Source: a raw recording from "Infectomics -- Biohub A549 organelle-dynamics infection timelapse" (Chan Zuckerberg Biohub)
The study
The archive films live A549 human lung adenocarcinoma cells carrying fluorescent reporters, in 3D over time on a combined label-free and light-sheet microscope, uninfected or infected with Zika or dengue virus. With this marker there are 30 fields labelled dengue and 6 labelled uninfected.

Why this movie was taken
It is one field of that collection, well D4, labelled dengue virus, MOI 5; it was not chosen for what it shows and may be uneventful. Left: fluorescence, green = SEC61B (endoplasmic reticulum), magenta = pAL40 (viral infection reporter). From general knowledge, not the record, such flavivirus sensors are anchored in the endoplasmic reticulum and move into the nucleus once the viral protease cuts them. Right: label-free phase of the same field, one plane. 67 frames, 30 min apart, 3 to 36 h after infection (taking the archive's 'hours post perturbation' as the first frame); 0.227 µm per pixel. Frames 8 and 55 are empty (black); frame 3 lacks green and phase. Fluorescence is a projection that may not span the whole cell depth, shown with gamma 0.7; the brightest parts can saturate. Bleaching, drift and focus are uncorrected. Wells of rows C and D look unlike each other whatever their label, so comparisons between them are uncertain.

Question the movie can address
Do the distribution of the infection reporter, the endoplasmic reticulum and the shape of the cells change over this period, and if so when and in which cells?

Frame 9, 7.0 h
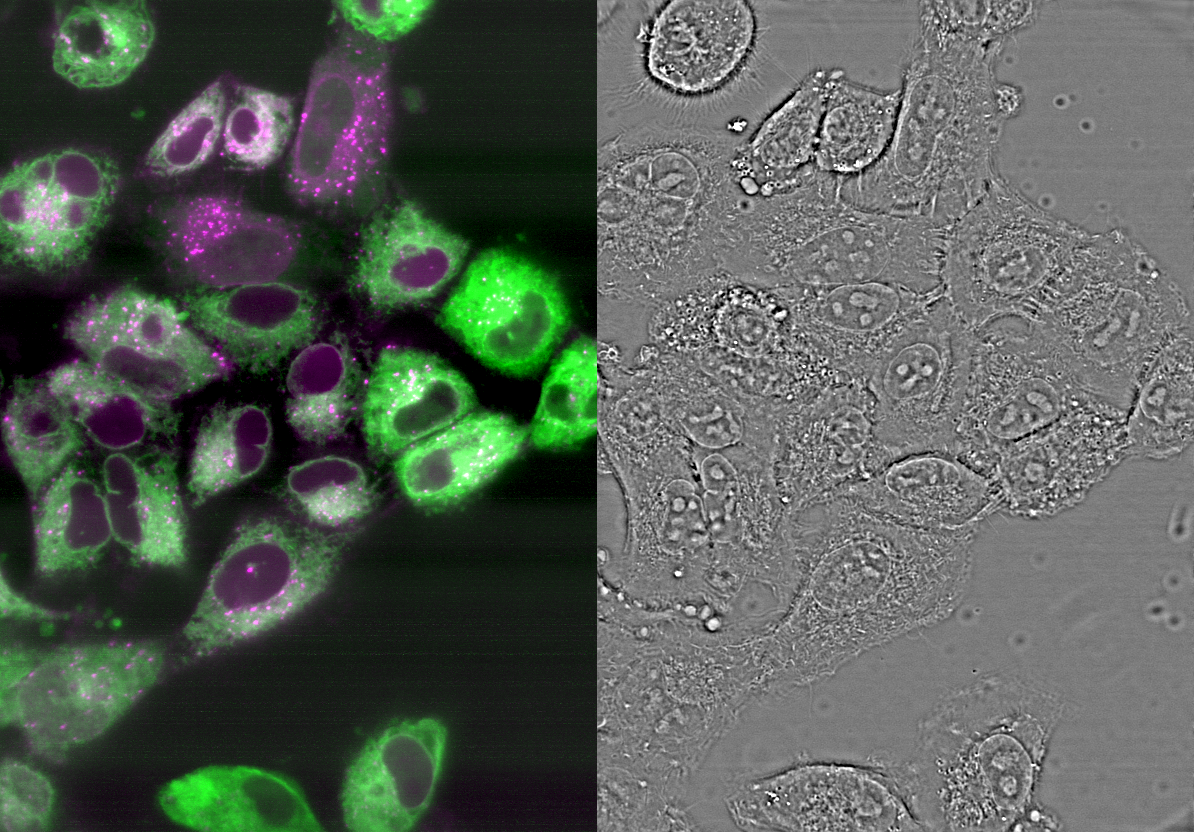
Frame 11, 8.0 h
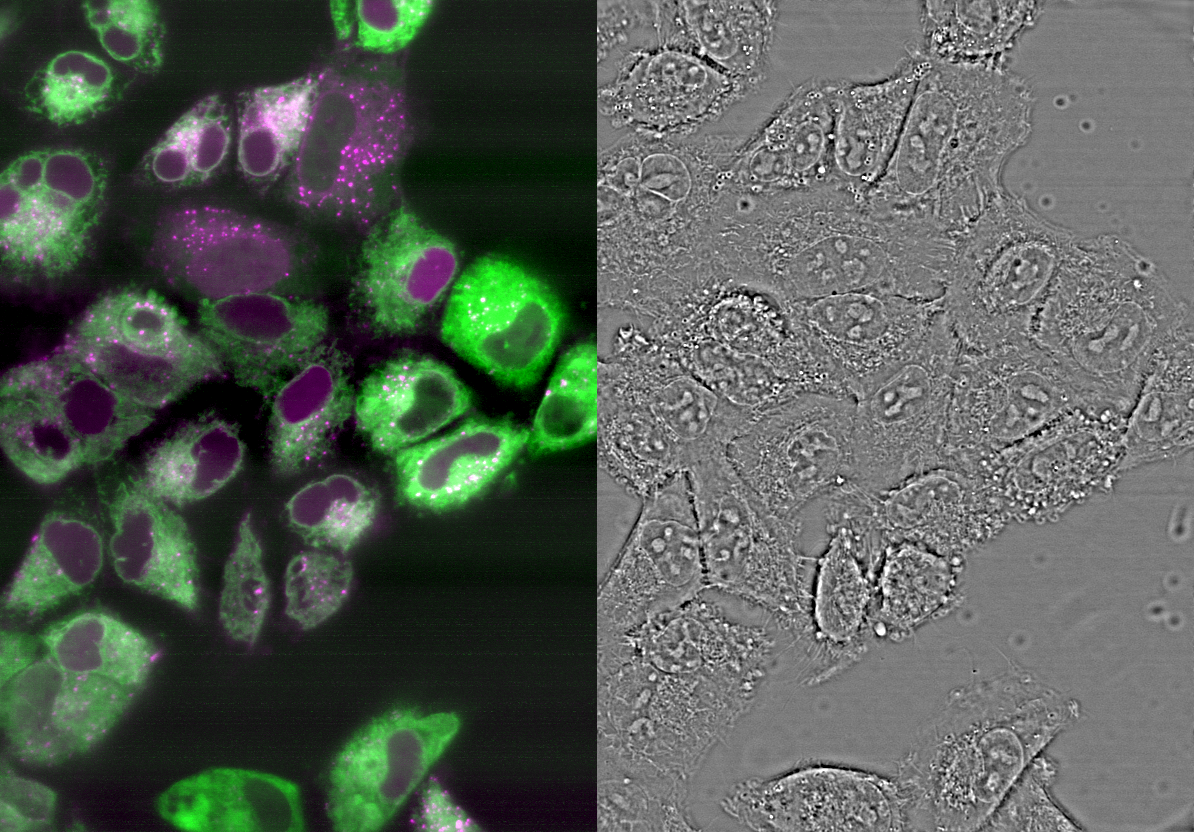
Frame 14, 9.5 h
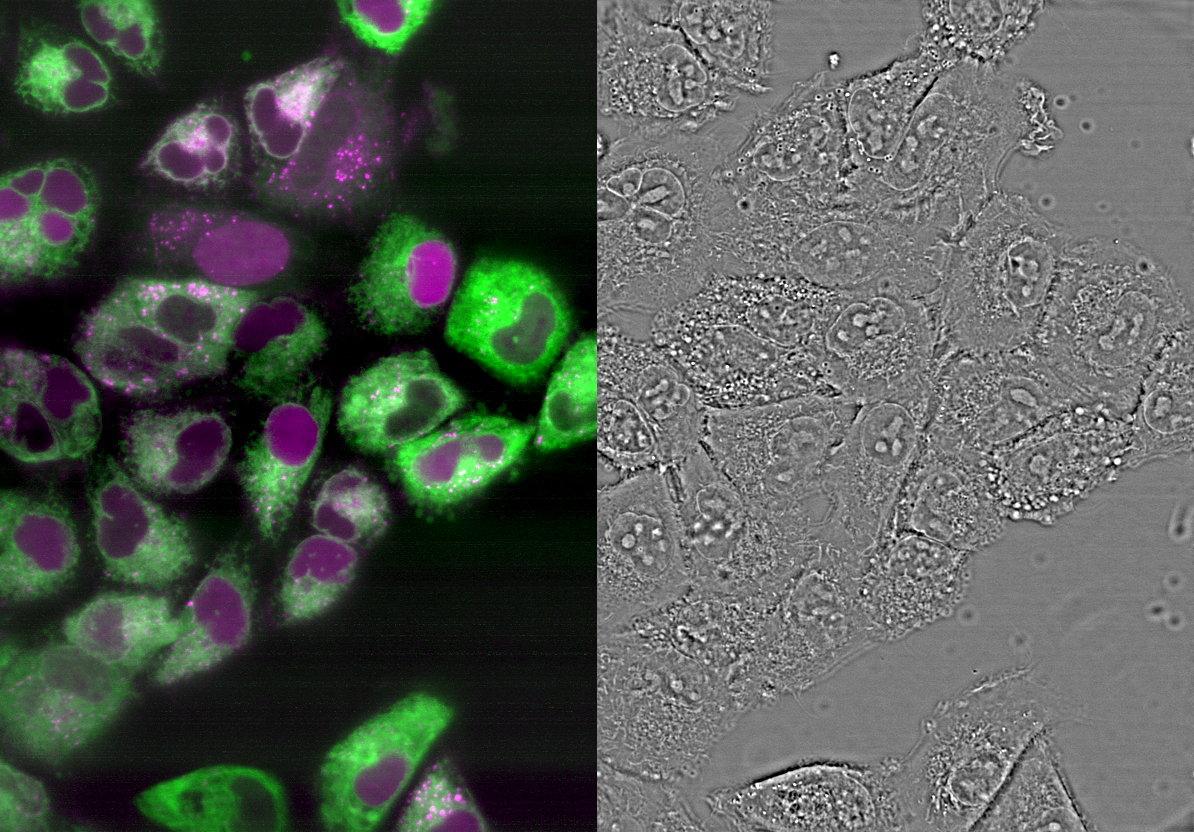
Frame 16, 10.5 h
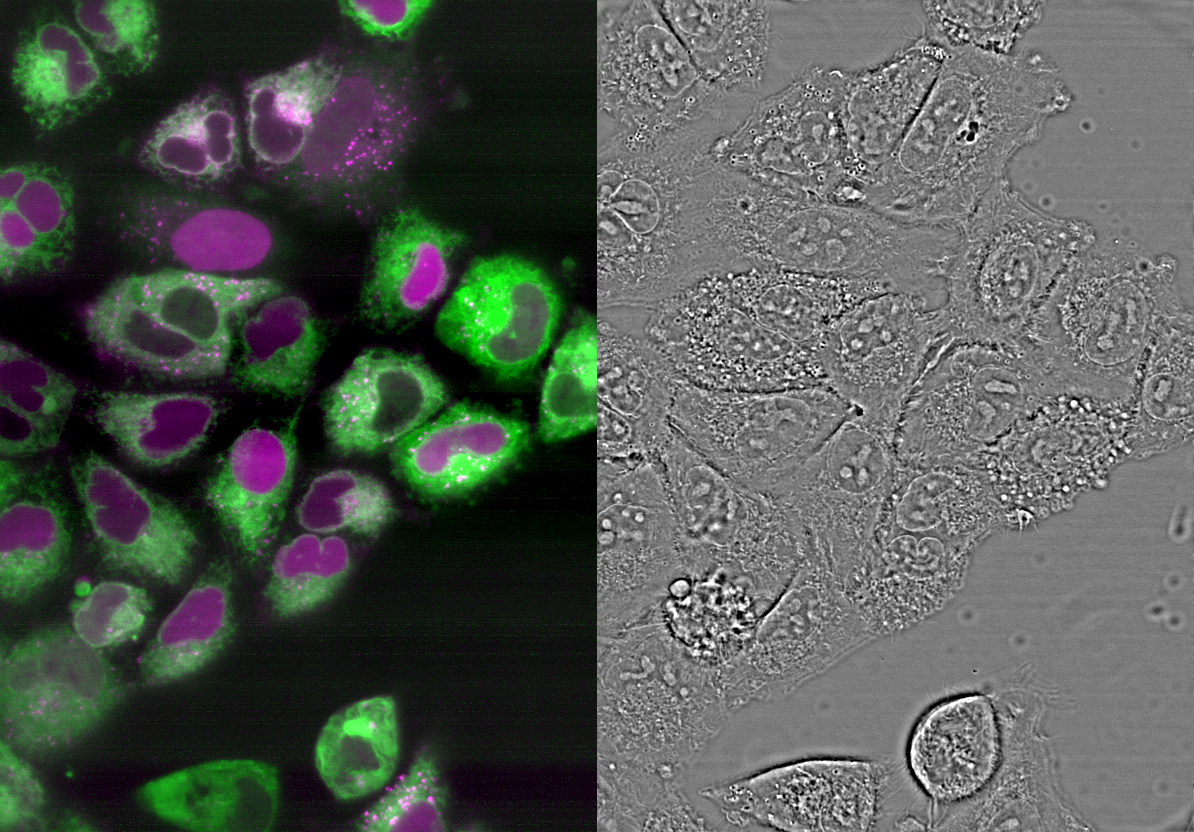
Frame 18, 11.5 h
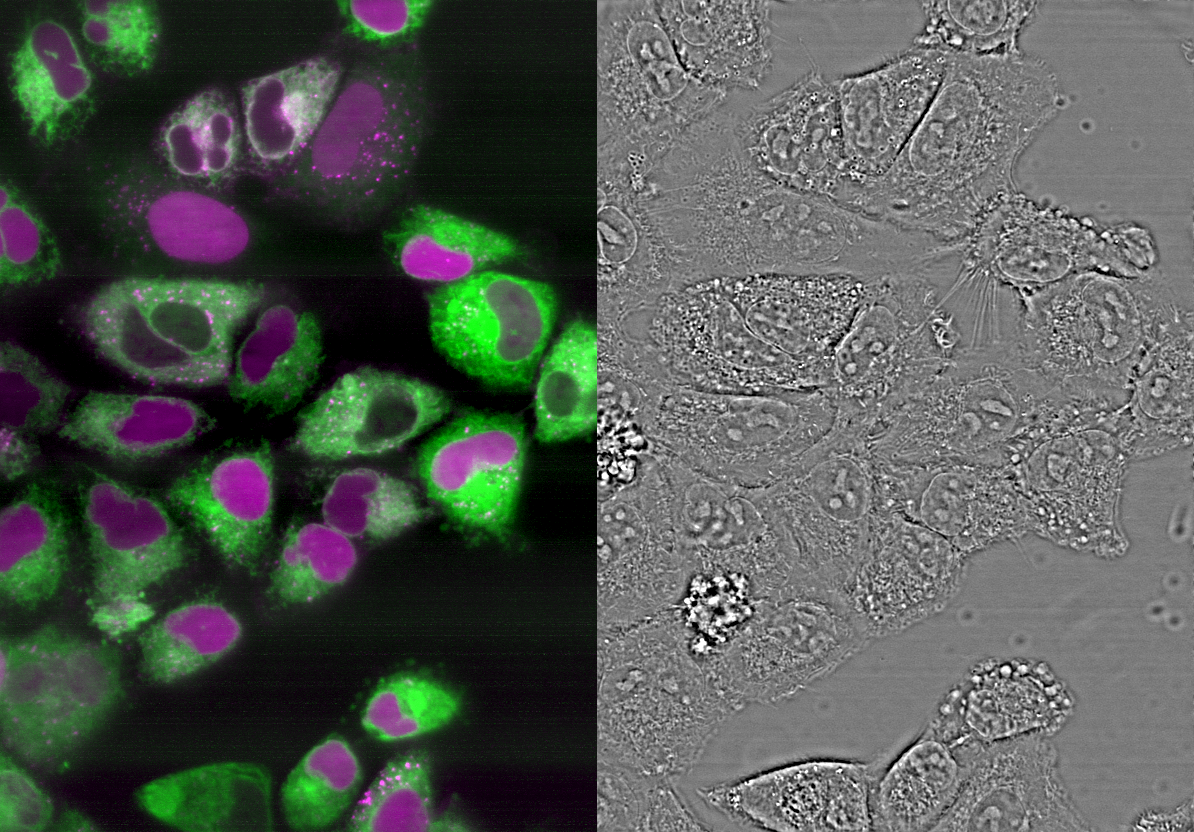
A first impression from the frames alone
Sister cells born before the response switch on at similar times, while neighbouring pairs differ by hours. Seen: the sisters from the 8.0 h division both hold nuclear reporter by about 9.5-10.5 h. The central cell's two daughters, one becoming the elongated left responder and the other the upper member of the touching pair, both fill at about 12-13 h. The two upper daughters stay dim and lobed until about 15-18 h, and one then leads. The mothers had little nuclear reporter when they divided, so inheritance of a released pool does not readily explain this. Inference: onset may be set before division, by viral genomes or a host permissive state shared by the sisters. Flattening after division could also set timing. The sample is three pairs tracked by eye, and touching cells limit certainty.

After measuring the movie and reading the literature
Some sister cells show infection together, others don't
In one dengue movie, four of seven early sister-cell pairs switch on the infection reporter within 1.4 hours of each other, one pair is about 3 hours apart, and two probable pairs differ by many hours or for good, so these data cannot tell whether timing is set before the cell divides.

The decisive test, sisters against unrelated neighbours matched for age and density across many fields, could not be run; what follows is one field, seven early pairs.

Dengue-labelled A549 cells carry a reporter expected to enter the nucleus when cut by viral protease (general knowledge). The first reader saw three sister pairs switching on at similar times while neighbouring pairs differed by hours, and suggested that timing is set before division.

Those three pairs hold up. Two mothers are seen rounded or dividing; the third divides during blank frame 8, with one mother before and two newborns after. Sister onsets are 11.5/11.8, 10.0/9.5 and 19.1/16.2 h. The central and upper pairs, born together, respond 4-8 h apart, and two touching unrelated cells differ by 2.3 h. The central mother's nucleus was unfilled; the spread mother's was near the top of the unfilled range; the upper one cannot be judged.

Four more early pairs were left out. Two are fairly concordant (0.8 and 1.4 h). Two are not. In one, a newborn fills at 9.2 h while its probable sister is dark at 9.5 h, where tracking is secure, and apparently to 18.5 h. In the other, one rounded cell gives two nuclei; one fills at 18.6 h and the other stays dark to 36 h, when the first cell dies and the second remains spread. Colour ratios fit sisterhood, but overlap in the projection leaves both pairs probable, and a tracking error there could create the discordance.

So 4 of 7 pairs agree within 1.4 h and 2 of 7 disagree strongly. The permutation p is 0.06-0.19 across onset definitions; without the second discordant pair only, 0.14-0.32; without both, 0.01-0.12. Selection decides the answer. Moreover, unrelated central and top-left pairs, born within about half an hour, differ by only 0.7-1.8 h.

Other movies add no clear repeat: three show no nuclear filling in the frames viewed, and D3_0002 offers one presumed pair, 1.7 h apart.

The likeliest reading is ordinary and inferred: sisters share cytoplasm and early viral products, while unequal sharing or chance separates some. No viral genome or host marker was imaged, so whether onset is set before division is untested. The nearest paper opened, PMC9640912, times a similar dengue reporter cell by cell; the passages read contain no sister comparison, which is all that would be new.

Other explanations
1. No sister effect beyond selection and small sample; about 30%. For: 2 of 7 pairs discordant; p = 0.06-0.19; A and H similar though unrelated. Against: the true pairing is the best of 15 for the reported three, and removing both uncertain pairs gives p = 0.01-0.12.
2. Onset follows time since division or cell-cycle phase, shared by sisters; about 12%. For: C fills within about 2 h of birth; A and H, born together, fill at 11.5-13.3 h. Against: B, born with A, fills at 16-19 h, and U3, not seen to divide in the frames tracked, fills at 7.2 h (coarsely tracked).
3. Shared reporter expression sets the apparent onset; about 8%. For: B has very bright ER reporter and its gap falls from 2.9 to 1.5 h at half-maximum; H changes class with threshold. Against: F1 and F2 have similar ratios yet different outcomes.
4. Inherited released nuclear pool. Disfavoured for A; a small pool is not excluded for C, and B cannot be judged. Divisions after onset do give bright daughters at once; they were excluded.
5. Projection or tracking error. D and F lie among overlapping cells, so a wrong assignment could create their discordance. It would not create the concordance of A and C.

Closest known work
Nearest opened: PMC9640912 (passages read), FlavER, an ER-anchored dengue-protease reporter in U2OS; nuclear entry from about 8 h, half-maximum about 14 h on average, 23 cells fitted singly. Same: sensor logic, timing, per-cell half-maximum. Left as new: comparing sisters, which was not found in the passages read.
PMC5850402 (passages read): Zika protease NLS-GFP reporter in A549, first nuclear GFP at 8-9.5 h, suggested for studying mitosis. Differs: virus, no sister comparison in the passages read.
Openings seen in search only, not opened: PMC6418128, sister mouse embryonic stem cells show correlated, often synchronous transcription; PMC6299096, sister colon cancer cells share fate under cisplatin, not explained by proximity; PMC6039982, A549 lineage correlations under a marine toxin. None concerns viral onset.

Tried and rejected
Automatic nuclear segmentation split or missed unfilled nuclei. Nucleus-to-ring ratio was not used because neighbouring bright nuclei enter the ring. Pairs whose mother was already positive were excluded as trivial inheritance. A single fixed threshold was not trusted alone (H at 0.30, B at half-maximum). My first draft said that all three mothers were followed through mitosis; the upper one divides in blank frame 8, so this is corrected.

